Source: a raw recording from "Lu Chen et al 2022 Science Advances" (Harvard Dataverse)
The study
Six awake, head-fixed mice were filmed with a miniscope over barrel cortex and a behaviour camera while air, heat or von Frey filaments were applied to the face, with full or no whiskers. Other mice had fibre photometry. The authors' code scores stimuli, whisking and wiping.

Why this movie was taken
It is one routine session of that set, not chosen for its content: C57 mouse c2h3 on a wheel, whiskers intact, radiant heat (halogen lamp, 4-5 s) to the whisker pad every 20-30 s. Neurons in layer 2/3 around the C2 barrel express synapsin-GCaMP6f. Large left panel: local dF/F (brighter = more calcium), smoothed, broad background changes subtracted; black = each pixel's 30th percentile, white = +4.1%; vessel outlines can come from motion or blood volume. Top right: raw fluorescence, half size. Bottom right: mouse camera, log contrast, nearly dark with the lamp off; whisk cycles are not resolved. 160 frames, 0.2 s each (mean of 4), 117.4-149.4 s of a 36-min recording. Lamp on: frames 21-46 and 121-146. Brain panels are rigidly motion-corrected; contrast is fixed; camera sync is approximate. Pixel size unknown.

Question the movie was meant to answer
Does calcium signal in barrel cortex, or the mouse's behaviour, change around noxious heat to the whisker pad, and if so where and when?

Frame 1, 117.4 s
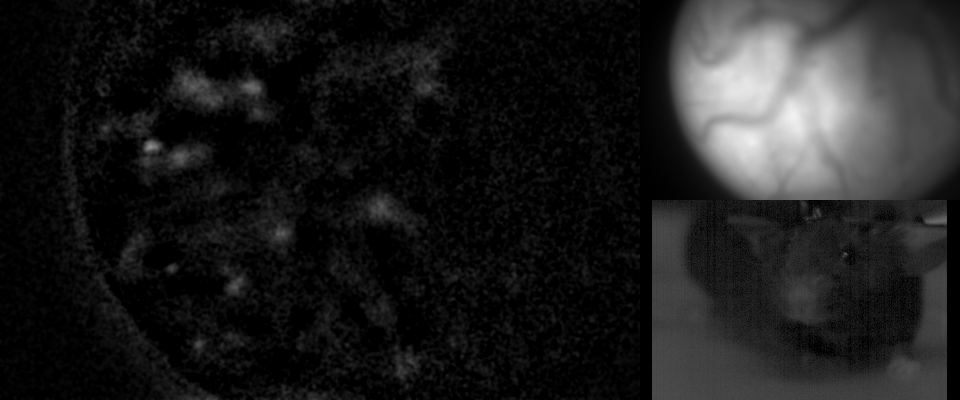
Layer 2/3 neurons around the C2 barrel are already sparsely active before any heat. A few compact GCaMP6f patches stand above their own low baseline while most of the field stays near it. Synapsin drives the sensor in excitatory and inhibitory neurons alike, and one-photon light scatters, so each patch may be one cell or several plus neuropil. The patches cluster where raw fluorescence is strong. The dimmer side looks silent, but weaker expression or poorer focus there could hide activity. Surface vessels cross the window as dark branches because haemoglobin absorbs light.

From other work, whisker follicle and facial skin afferents run through the trigeminal ganglion and brainstem to the thalamus, then to barrel cortex. Touch dominates this pathway, while heat excites separate thermal and nociceptive fibres, many using TRPV1. Whisking, running and arousal also modulate these neurons, and layer 2/3 typically fires sparsely.

Radiant heat will warm the whisker pad without touching it, testing whether nociceptive input recruits this cortex or whether any change instead follows movement such as whisking or wiping.

For now the lamp is off and the mouse sits with its snout clear of its paws, with no wiping evident. The present calcium signals are therefore probably ongoing activity, perhaps tied to whisking, which this camera cannot resolve.

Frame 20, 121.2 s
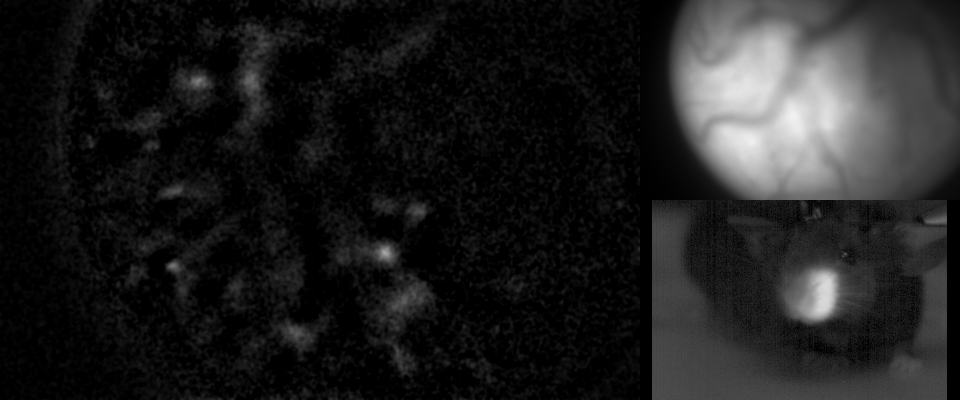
Layer 2/3 activity keeps changing hands among small groups of neurons until the lamp comes on. One patch persists through most of the wait while fading. A row of neighbouring patches brightens around 118.6 s and sinks by 120 s, and two compact spots near the window edge stand out by 119.4 s, then dim over the next second or so. Brightening followed by slower decay fits brief spike bursts read through GCaMP6f. Since no heat was present, this turnover is the background any heat response must exceed.

Lamp light now covers the whisker pad, and the snout and paws have not visibly moved. A different set of patches is bright, but the pattern had already been reshuffling at this pace, and no field-wide rise is seen. Skin probably needs longer to reach nociceptor threshold, so any link this early could equally reflect lamp onset or arousal. The elongated streaks, one along a vessel, may be motion or blood-volume change.

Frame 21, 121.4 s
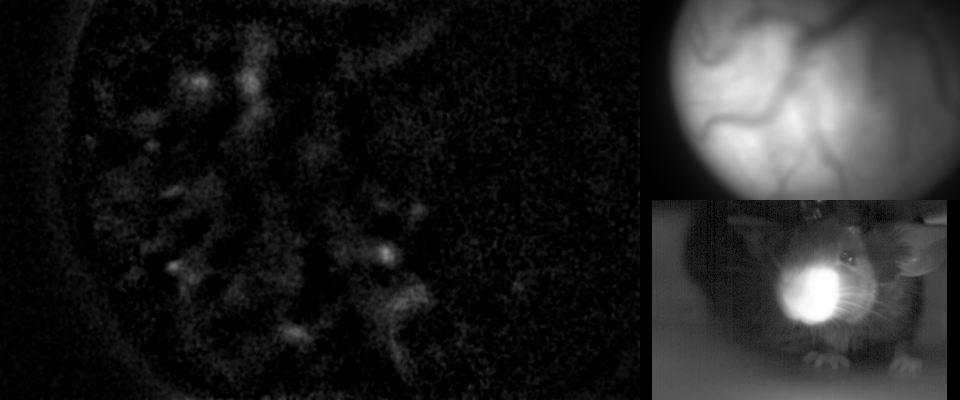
Layer 2/3 has not visibly answered the heat yet. The same neuron groups that were active at 121.2 s are still active, most of them unchanged or slightly dimmer. No new group joins them and there is no field-wide rise. Calcium outlasts spikes, so these patches probably carry over from activity that began before or around lamp onset.

The lamp was still coming up in the previous frame, and its light now floods the snout and whisker pad. The extra light shows the mouse's state: the near eye is open, the whiskers fan out from the pad, and the forepaws are down, with no flinch or wipe. Paws and whiskers appear because they are lit, not because they moved. Raw fluorescence does not jump, so lamp light is not obviously leaking into the cortical signal.

The skin is probably only starting to warm. TRPV1 opens near 43 °C in other preparations, so nociceptor firing, if it comes, likely lags the light.

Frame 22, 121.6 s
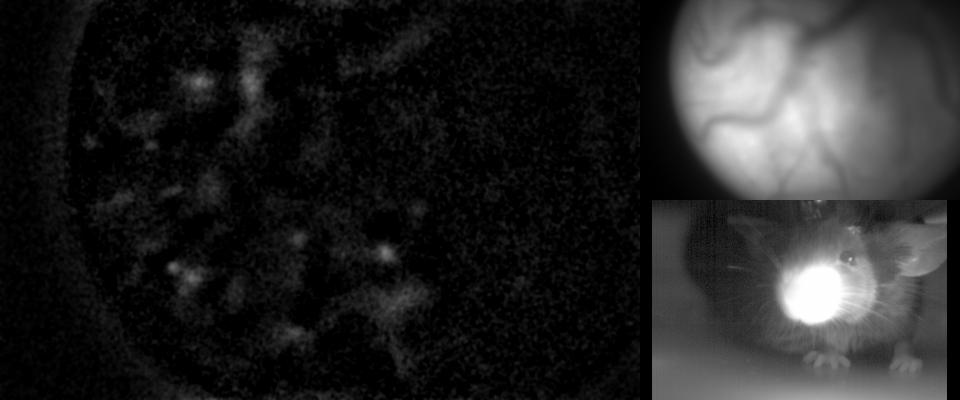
Layer 2/3 adds two small rises about 0.4 s after the lamp's first glow, probably too soon for warmed skin to have caused them. The same neuron groups still carry most of the signal, and several compact patches, including the brightest one from 121.4 s, are a little dimmer, as expected if GCaMP6f is reporting calcium left from earlier spikes. One small spot between the established patches, near its baseline at 121.2 s, has been climbing since 121.4 s, and a patch near the window edge brightens with it. Both are still weaker than the turnover seen before the lamp, so they cannot be assigned to heat.

The lamp had not reached full output at 121.4 s as that note implied: the snout, fur and whiskers are more strongly lit now, probably because a halogen filament takes a fraction of a second to heat up. Skin warming therefore started gradually, and follicle and skin nociceptors have probably had little effective heat so far. Lamp onset itself, arousal or chance fit these early rises better.

The mouse keeps its eye open and both visible forepaws down, with no withdrawal or wipe. Whiskers on the far side appear because they are now lit, which says nothing about whisking.

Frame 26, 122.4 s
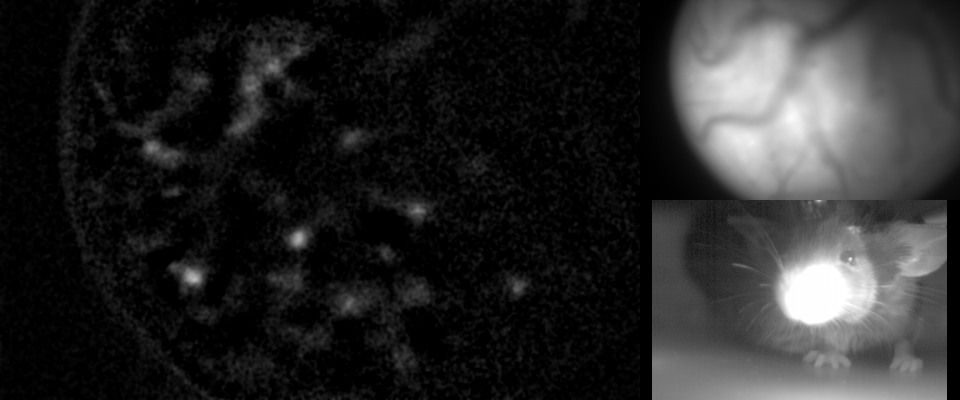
About a second into the heat, several separate layer 2/3 groups are active while others go quiet. The small spot and the window-edge patch that began rising by 121.6 s have kept climbing, so both were real calcium rises, though they began before the skin can have warmed much. A second window-edge group strengthens from about 122.0 s, and between 122.2 and 122.4 s further compact patches emerge in scattered places. One lies on the dimmer side, so neurons there can be detected. Meanwhile the brightest patch of 121.6 s decays.

The later recruits could be an early heat response. Whisking, arousal or chance turnover could also produce them, and one trial cannot separate these. Curved streaks following vessels, strongest around 122.0-122.2 s, suggest slight brain motion or a blood-volume change.

The mouse keeps its eye open and forepaws down, without wiping. Its far-side whiskers do move: between 121.8 and 122.2 s, with the lamp nearly at full output, single shafts double and settle at a new angle, then hold still. A small whisker or facial movement therefore accompanies or just precedes the recruitment, and could be part of its cause.

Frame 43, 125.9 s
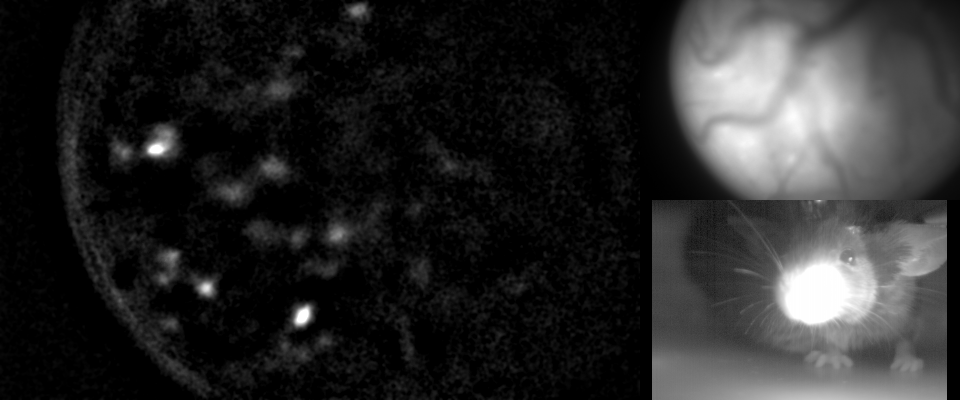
During the later part of the heat, layer 2/3 activity becomes stronger in a few places while compact activity stays sparse. Two groups dominate. The second window-edge group, already rising at 122.4 s, and another that starts at about 122.6 s both reach the display limit by 124.2-124.6 s and stay there to 125.9 s. A plateau that long suggests repeated firing, though clipping hides their true time course.

Other groups take turns: the spot that was climbing at 122.4 s peaks near 122.8-123.0 s and fades, a neighbour of the second group peaks around 123.8 s and declines, and a compact spot sharpens after 124.6 s. Raw fluorescence also swells across the field by about 4% on the display scale between 121.8 and 124.0 s, a broad rise the local panel subtracts; a slightly smaller swell came at 118.6 s without heat.

The timing fits nociceptive drive, but the mouse visibly moves its whiskers at 123.4-123.6 s and again at 125.0-125.7 s. Both dominant groups began rising before the first of these bouts, while the whiskers held still, yet movement or arousal could sustain them. The forepaws stay down, without wiping. Rim and vessel streaks suggest slight brain movement or a blood-volume change, making fainter patches less certain.

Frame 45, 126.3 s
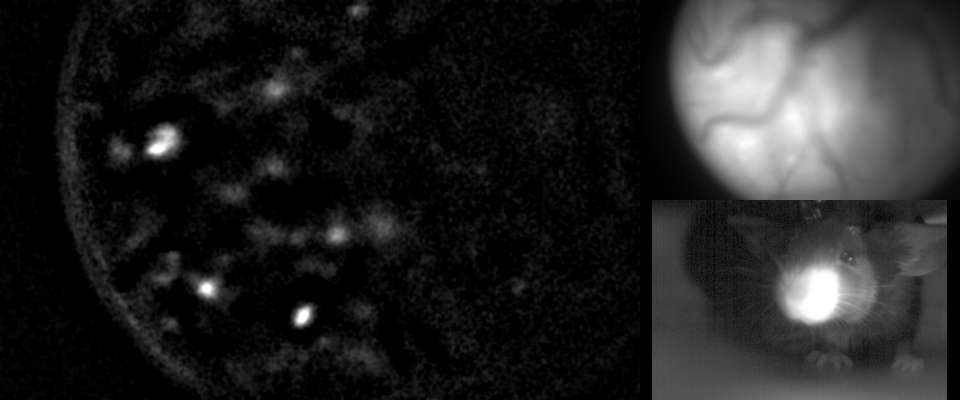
Layer 2/3 keeps its heat-period activity as the lamp starts to dim. The two dominant groups remain at or near the display limit, and the part of the window-edge group beside its bright core strengthens, which could mean a neighbouring neuron or dendrites joining in. The compact spot that sharpened after 124.6 s brightens further, and a diffuse patch emerges from 126.1 s beside an already active group. Its blurred outline suggests neuropil or cells out of focus. Two central patches fade meanwhile, so the response is still mixed and sparse.

The shrinking glare on the snout fits a cooling halogen filament. The skin should cool more slowly than the light falls, so nociceptors could keep firing for a while. Calcium persisting now therefore cannot separate continued heat input from GCaMP6f decay, whisking or arousal.

The mouse keeps its eye open and forepaws down, without withdrawal or wiping. Its whiskers fade from view largely because less light reaches them, so their movement can no longer be judged well.

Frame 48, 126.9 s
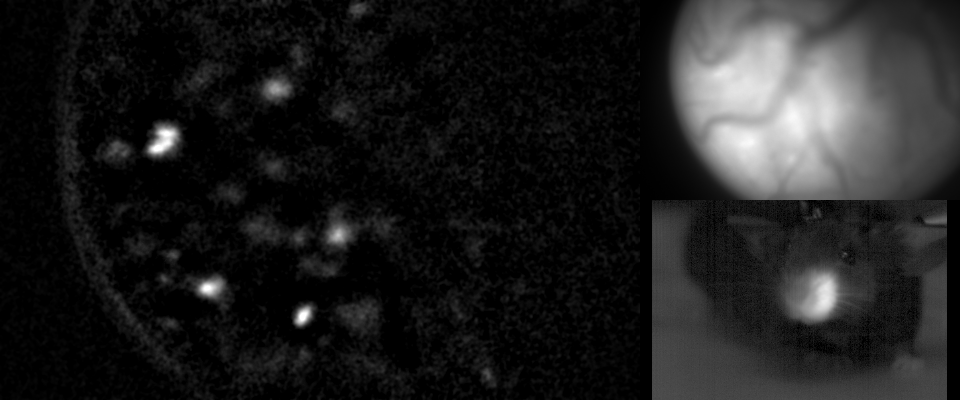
Layer 2/3 activity outlasts the lamp's fall and is still shifting between neurons rather than shutting off. In the window-edge group, the part beside the core keeps strengthening until it nearly matches the core, supporting a second neuron or a dendrite joining in. The compact spot now has an active neighbour merged with it, and a group farther up the field brightens. These rises imply new spiking, since leftover calcium could only decay. The second dominant group stays near the limit but looks slightly smaller.

The diffuse patch that appeared around 126.1 s has largely faded, so it was brief, while another diffuse patch builds beside the second dominant group. Still-warm skin could be driving nociceptors, but whisking, arousal or ordinary turnover could equally explain this mixture.

The window rim is fading, perhaps as slight brain motion or a blood-volume change subsides. The mouse's snout stays in place with no visible wipe; its paws and whiskers disappear as the light falls.

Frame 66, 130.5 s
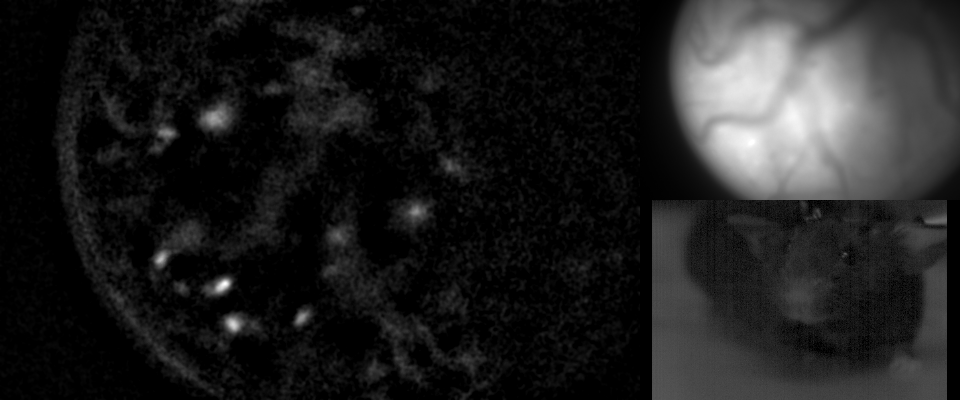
Layer 2/3 winds down the activity that dominated the heat, while other neurons become active after the lamp has gone dark. The window-edge core falls to half in a little under 2 s after it leaves the display limit, while the second dominant group needs more than 3 s. Briefer patches earlier in the movie halved in 1-2 s, so the core's fall could be mostly indicator decay, and only the second group clearly suggests firing that tapers off.

Meanwhile a patch beside the window-edge group emerges by 129.3 s and holds. Small spots near the lower window rim strengthen from 129.3 s, and another appears on the dimmer side by 130.5 s. The paired compact spots fade, then one side brightens again, meaning renewed spiking or a close neighbour. Cooling skin, lingering nociceptor input or arousal might drive this, but similar turnover preceded the heat.

Raw fluorescence swells by about 4% across the field between 129.3 and 130.5 s, as large as the swell during heating but with no lamp, and broad bands brighten along the large vessels with it. A passing blood-volume change, brain motion or broad neural activity could each contribute. The mouse makes no visible withdrawal or wipe, although whisking is hidden in the dark.

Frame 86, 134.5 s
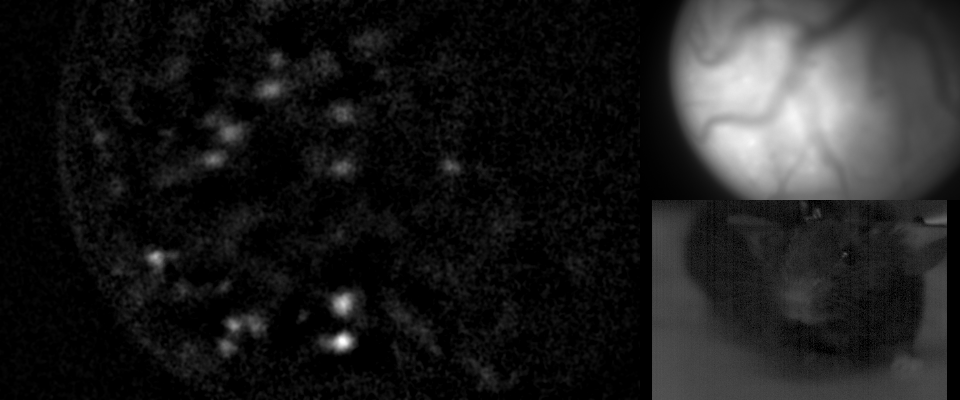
Layer 2/3 neurons keep trading activity with no heat present, and some now become about as bright as those that dominated during heating. Among the small groups near the lower window rim, one peaks around 131.1-131.9 s before breaking into weaker neighbouring spots. Another stays bright until about 133.1 s and then dims, while an elongated one fades almost completely. Such staggered time courses suggest separate spike bursts rather than one shared decay.

Between 133.1 and 133.9 s, two neighbouring patches light up together and stay bright to 134.5 s, probably through shared input or local coupling, though chance remains possible. They rise over 6 s after the lamp dimmed, so strong, sustained activity alone cannot mark a heat response.

The bright vessel bands and rim glow largely fade by 132.5 s, consistent with transient brain motion or blood-volume change. The mouse makes no visible wipe and keeps its body still. Its near ear shifts slightly around 132.7-133.5 s, hinting at a small posture or arousal change near the time the paired patches start, but whisking stays hidden.

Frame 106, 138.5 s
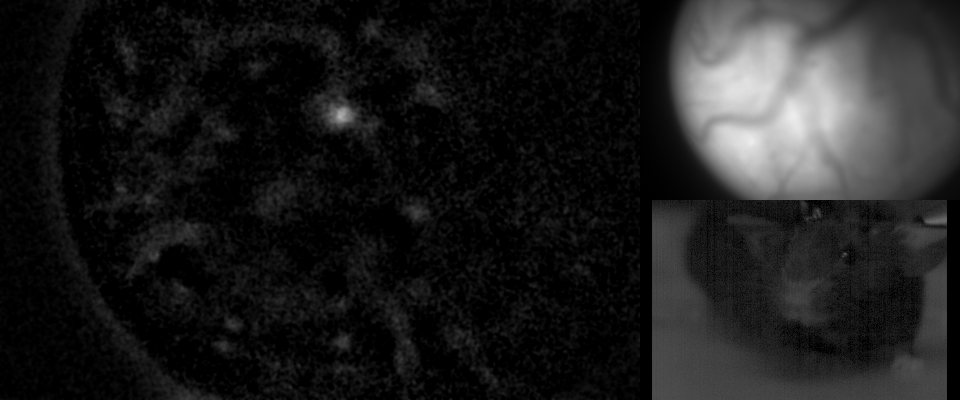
Layer 2/3 becomes much quieter about 12 s after the heat, until one group breaks the lull. The two neighbouring patches that lit up together fade in step from 134.5 to 137.9 s, strengthening the case for shared input, although a common imaging change could dim both. Most other groups fade too. A few first have brief bursts of their own: a diffuse patch around 135.1 s and a compact one near the upper window edge from 135.9 to 137.1 s.

By 137.9 s almost nothing compact stands out, and raw fluorescence reaches its lowest level so far, about 4-5% below 134.5 s. Then a site that was moderately active at 134.5 s and had since faded brightens sharply by 138.5 s, implying fresh spiking in the same or adjacent neurons, with no heat present.

The lull appears in raw as well as local signal, so reduced input or a change in brain state is plausible. However, the rim and vessel streaks strengthen from about 135.9 s, so brain motion, defocus or blood-volume change may exaggerate it. The mouse's whisker pad changes shape at 138.1 s, just before the site brightens, so a small facial movement ends the still period. It does not visibly wipe.

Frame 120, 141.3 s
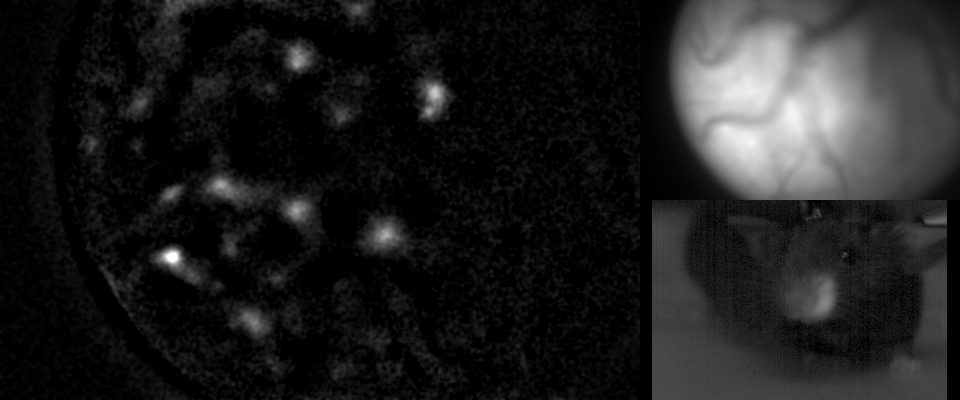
Layer 2/3 comes out of its lull before the second heating begins. The site that fired at 138.5 s stays bright for about a second, then decays, while a neighbour rises by 138.9 s. Several groups near the window edge appear by 139.5 s; one peaks around 140.3 s and fades as another climbs to the display limit. By 140.9 s, with the snout still dark, a further scattered set is active together, and most of it strengthens to 141.3 s. Raw fluorescence swells by about 4-5% from 138.1 to 140.5 s, then starts to fall.

Lamp light is only now reaching the snout, so warmed skin cannot have started this recruitment. Any heat response must now be judged against a rising local baseline. The mouse's whisker pad keeps changing shape through this period, so facial movement or whisking, with the arousal that goes with it, is a likely contributor, though a spontaneous network shift remains possible. Anticipation is untested here. The rim's broad glow shrinks to a thin edge as activity returns, so slight brain movement or refocusing may contribute, though it would not easily explain groups that rise and fall at different times. The mouse makes no visible wipe or withdrawal.

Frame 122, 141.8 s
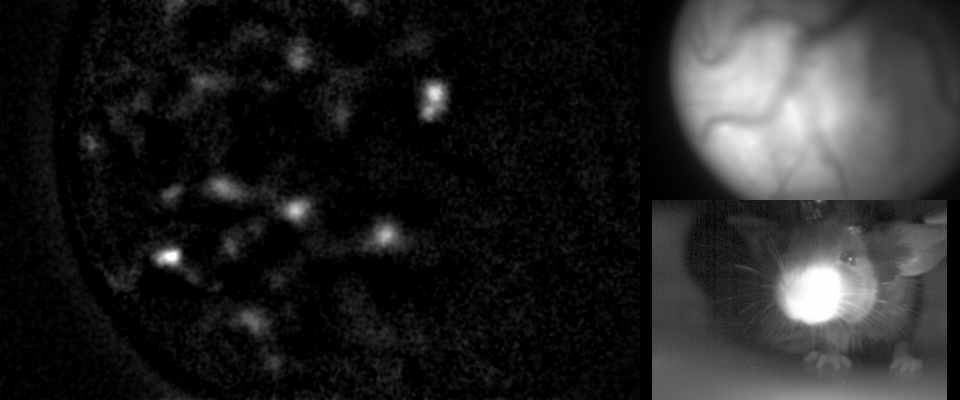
Layer 2/3 is carrying over the burst that began before the lamp rather than answering the heat. The same scattered groups stay active from 141.3 to 141.8 s, and no strong new group joins them. Recruitment has largely stopped: the upper group, the lowest one and the tail beside the brightest window-edge core all dim, as expected if GCaMP6f calcium is decaying after spiking eases. The pair of touching spots nearest the dimmer side instead brightens slightly, and a central group holds or gains a little, so some neurons are probably still firing. These gains continue a rise that predates warming, so they cannot be credited to nociceptors.

The lamp takes about half a second to flood the whisker pad, so the skin has probably gained little heat, much as at 121.6 s in the first trial. The mouse keeps its eye open and forepaws down, without withdrawal or wiping. Its whiskers and paws emerge because they are now lit, so whisking remains untested.

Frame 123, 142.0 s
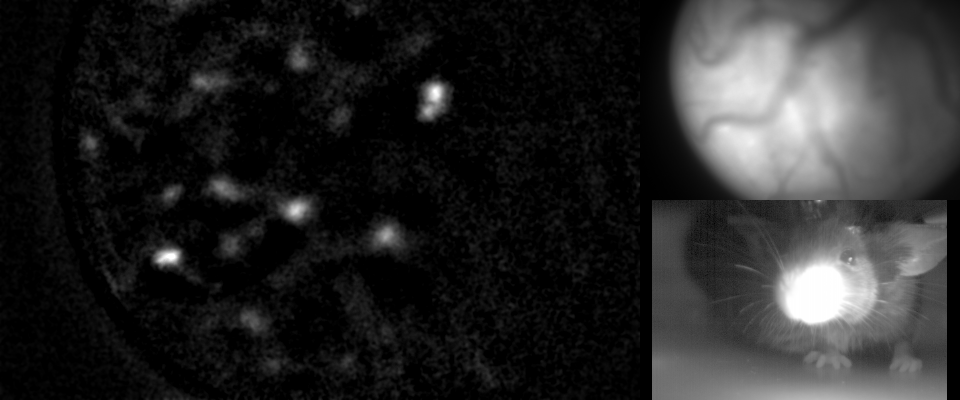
Layer 2/3 still shows no separate heat response about 0.7 s after the lamp's first glow. The same scattered groups remain active, led by the window-edge core and the touching pair nearest the dimmer side. The pair and the central group hold their level instead of decaying, so some of their neurons are probably still spiking. The tail beside the window-edge core fades further, consistent with calcium clearing. Faint streaks near the lower vessels are too elongated to assign to neurons and could be slight motion or blood-volume change.

The snout, fur and whiskers are still brightening, so the lamp had not finished rising at 141.8 s. Follicle and skin nociceptors have probably received little heat. The mouse's eye stays open and its paws stay down. The far-side whiskers visible in both frames hold nearly the same position, so no large whisker movement accompanies this activity, although faster whisk cycles would be missed.

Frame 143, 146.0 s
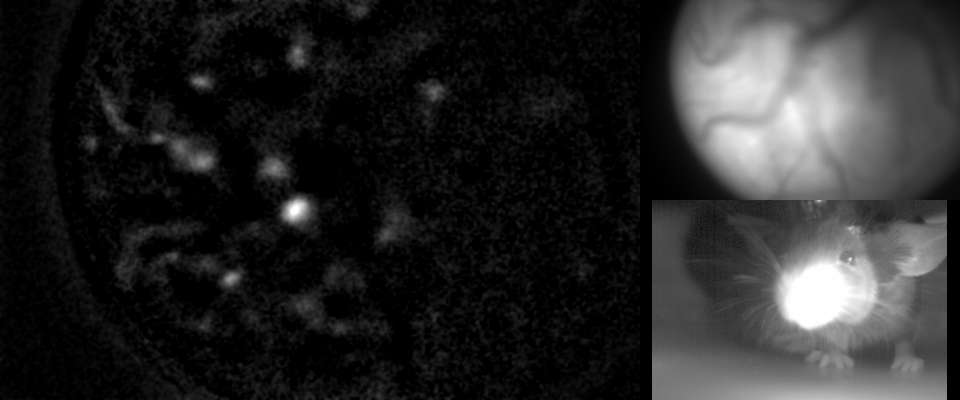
Layer 2/3 lets the pre-heat burst run down, then strengthens a partly different, still sparse set late in the heating. The window-edge core halves over about 3 s and the touching pair in 1-2 s, much as groups did without heat, so their fall need not reflect the lamp. Two upper groups instead strengthen by 143.4-144.0 s and then weaken, while a spot on the dimmer side appears briefly. The central group, carried over from the burst, sinks until about 144.4 s, then rebounds to become the brightest by 146.0 s, implying renewed spiking. A neighbour joins it by 145.4 s, and an elongated patch nearer the window edge strengthens afterwards.

These late gains fit accumulating skin heat driving nociceptors, but the mouse's whiskers move in the same period. They shift at 142.8-143.2 s, briefly at 144.4-144.6 s, and again from about 145.2 s to 146.0 s, when the lit snout also changes shape. The upper groups follow the first bout and the central rebound starts around the second, so movement-related input or arousal competes with heat, and the approximate camera sync leaves their order open.

Curved vessel streaks also strengthen, probably from brain motion or blood volume. The forepaws stay down, without wiping.

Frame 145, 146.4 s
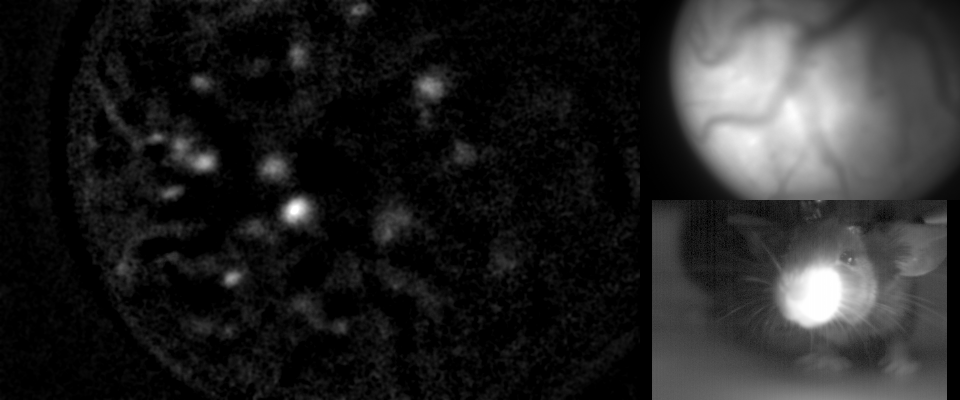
Layer 2/3 recruitment is still spreading as the lamp begins to dim, and the whole field is now brightening as the mouse starts to move its forelimbs. Raw fluorescence has climbed by about 4% since 145.4 s, on the dimmer side as well, a broad rise the local panel subtracts. Lamp light is not the cause, because the raw signal did not jump when either heating began. Widespread neuropil or out-of-focus activity could explain it, as could a blood-volume or focus change.

On top of that, the upper group bordering the dimmer side strengthens steadily from 146.0 to 146.4 s. A spot farther into that side emerges at 146.2 s, and another rises beside the window-edge neurons. These gains imply new spiking, while the central group stays near the display limit and its neighbour holds.

The mouse's forepaws, sharp through 146.2 s, are smeared at 146.4 s while its eye stays crisp, so they probably moved within that frame, perhaps in a step on the wheel. They remain low, with no wipe. Some whiskers also shift, continuing the facial movement.

Warm skin could drive both the neurons and the movement. The broad rise slightly precedes the paw blur, but preparatory arousal, the earlier whisking or approximate camera sync could account for that order.

